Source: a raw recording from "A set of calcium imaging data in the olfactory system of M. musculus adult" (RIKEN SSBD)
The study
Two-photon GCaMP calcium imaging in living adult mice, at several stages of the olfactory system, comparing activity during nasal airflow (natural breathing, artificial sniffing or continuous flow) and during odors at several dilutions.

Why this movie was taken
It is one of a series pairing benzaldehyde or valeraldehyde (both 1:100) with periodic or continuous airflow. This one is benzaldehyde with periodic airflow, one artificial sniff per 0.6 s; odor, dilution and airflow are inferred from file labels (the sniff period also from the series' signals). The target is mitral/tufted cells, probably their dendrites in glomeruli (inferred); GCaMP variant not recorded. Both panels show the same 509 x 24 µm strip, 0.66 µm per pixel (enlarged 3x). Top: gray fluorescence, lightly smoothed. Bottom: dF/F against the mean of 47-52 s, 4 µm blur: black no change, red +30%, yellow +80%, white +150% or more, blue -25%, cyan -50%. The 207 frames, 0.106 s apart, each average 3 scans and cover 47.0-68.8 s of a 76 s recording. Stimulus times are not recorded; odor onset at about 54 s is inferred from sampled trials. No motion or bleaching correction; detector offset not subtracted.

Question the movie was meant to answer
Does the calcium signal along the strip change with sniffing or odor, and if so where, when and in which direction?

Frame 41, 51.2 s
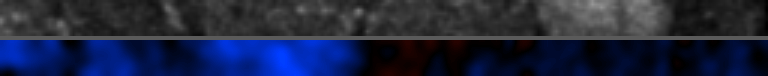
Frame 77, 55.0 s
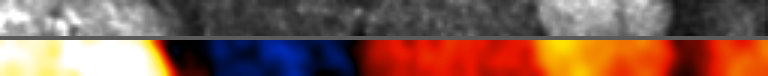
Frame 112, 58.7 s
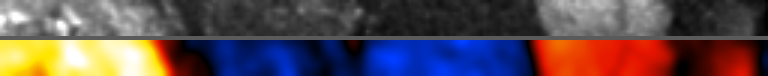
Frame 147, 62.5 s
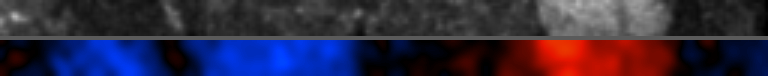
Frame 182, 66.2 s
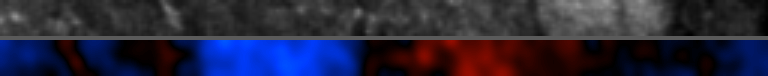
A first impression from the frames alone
Suppression of the adjoining stretch relaxes while the odor drive next door is still present but fading. The adjoining stretch is about 20% below its mean at 55.7-58.1 s but clearly less suppressed at 59.4-60.7 s, before the weak stretch collapses near 60.9 s. Over the same seconds the near end and weak stretch fade. If suppression tracks the strength of active neighbours, this favours lateral inhibition over simple sensory adaptation, which should deepen or persist while odor lasts. Slow phase drift of the displayed frames against the sniff could exaggerate the trend.

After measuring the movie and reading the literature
Odor suppression eases mid-odor; cause remains untested
In one patch of a mouse olfactory bulb, activity suppressed by benzaldehyde creeps back up slightly while the odor is still on; the patch also drifted up in both other benzaldehyde movies and in none of three valeraldehyde movies, but the evidence does not show that fading neighbours cause it.

No interneuron, sensory-axon or silencing data exist for this field, so the cause of the relaxation is untested. What can be judged is whether it is there and whether it behaves as neighbour-tracking inhibition should.

When benzaldehyde arrives, the near end and weak stretch brighten, while stretch C, some 150 µm further along and beside the compact domain, fires briefly and then falls about 20%. Averaged over whole sniffs C holds at -20.7% until about 58 s and reaches -16.9% in the 59.9 s cycle; the slope changes from -0.1±0.2 to +1.7±0.2 %/s. The displayed frames doubled this by sampling the returning sniff peak. In this movie alone the change only just exceeds pre-odor wander (+2.4 points against at most +2.2). It gains weight from repetition: C drifts up in 3 of 3 benzaldehyde movies, clearly in 131 and 128, and in 0 of 3 valeraldehyde movies.

The lateral-inhibition reading is not supported, though not excluded. C and the fading regions correlate at about -0.9 or stronger with near, but all are trends. Stretch B, closer to the strong drive, stays flat in 130; it does rise in 131, which favours the reader, as does C's fairly quick recovery after offset in 130. Against it, with valeraldehyde B's suppression deepens while neighbours fade and persists for seconds after they fall silent, in 2 of 2 movies, albeit in another stretch with another odor. In 128 C is excited yet climbs from 0.21 to 0.39 while the other regions fade.

I favour, at about 40%, a slow benzaldehyde-linked response of C itself added to early suppression. A strong competitor is slow recovery from suppression regardless of neighbours. In 131 C's resting level was probably some 16% lower than in 130 (assuming equal black level), so its small dip and climb past baseline may be carry-over and recovery rather than overshoot. I therefore no longer use 131 as evidence that equal drive gives unequal suppression.

Projection and averaging could produce part of the effect: strobing accounts for about half the displayed change, and per-movie baselines hide different resting states. Motion and repeated frames were not seen in 130 and 131.

The source paper was not found. The nearest opened work, PMC8059884, already describes facilitating, adapting and suppressive mitral/tufted responses over repeated sniffs, with suppression mostly shared by glutamate input. What is left is one modest case in one field.

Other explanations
1. Inhibition tracking near/weak/D (first reader), about 20%.
For:
- C correlates with near at -0.93 (130), -0.98 (131), -0.98 (128), but these are monotonic trends.
- B, nearer the drive, also rises in 131 (+3.3 points v pre-odor range -2.6 to 0.0; slope +1.2±0.3 %/s).
- After offset in 130 C recovers to -7.3% by 62.3 s; the gain fit predicts -2.6 to -5.5%.
Against:
- B is flat in 130 (+0.1±0.2 %/s).
- Under valeraldehyde, suppressed B deepens (-22.7 to -26.8%; -21.1 to -25.8%) while neighbours fade, and is still -17 to -20% some 7 s after offset (2 of 2). A different odor and stretch, so another mechanism could act there.
- In 131 C seems low before odor, with no odor drive next door (if black levels match).
- 131's gain fit overpredicts post-offset C (+34 to +41%; +6% seen), but long extrapolation and the shifted baseline make this weak.

2. Slow recovery or run-down of inhibition independent of neighbour strength, including carry-over between trials, about 25%. Fits 130, the return of peaks first, and 131's low start and climb; does not simply explain excited C in 128.

3. Peripheral: C's sensory input is inhibited by odor and adapts, about 10%. Not testable here.

4. Processing/artefact or baseline wander, about 5% for the three-movie pattern, higher for 130 alone. Strobing explains about half the displayed effect. Bleaching or scatter from fading bright regions would push C down.

The premise that sensory adaptation must deepen or persist is weak: adaptation of inhibition also relaxes.

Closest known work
Nearest: PMC8059884 (opened). Mitral/tufted glomeruli over repeated inhalations show adapting, facilitating and suppressive glutamate and Ca responses, slow rises, slow returns after offset, and slowly increasing responses recruited in weakly responsive glomeruli at higher concentration; Ca suppression was nearly always matched by glutamate suppression. Same: slow, odor-dependent per-glomerulus changes. Different: glutamate measured there. Left as new, as far as the passages read show: sniff peaks returning mid-odor in one suppressed stretch, in one trial.

PMC5719977 (opened): during 40 s odors strong mitral responses adapt, weak ones adapt little or rise. Different timescale; passages read do not address relief of suppression.

PMC11908152 (opened): more excitation accompanies more suppression across concentration; supports interglomerular inhibition in general, so favours the reader's class of mechanism, but not within-odor relaxation.

PMC4801895 (opened) and PMC3610170 (opened): background; no matching result in passages read.

PMC6597857, PMC4585128, PMC7335155: abstracts only.

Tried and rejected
Gray-panel dF/F overstates amplitude because a per-movie black level is subtracted, so colours were decoded; anchor colours were assumed from the legend (decode residual about 1-2 levels), and large blue values may be imprecise. Neighbour correlation rejected as proof: trends, and the sign flips in B under valeraldehyde. Strobe drift as the whole cause rejected: cycle means and harmonic fits retain the trend. Withdrawn from my first version: that equal drive gave fourfold different suppression in 130 and 131, and that 131 truly overshoots baseline; resting levels probably differed. Also withdrawn: that B never relaxes under benzaldehyde.

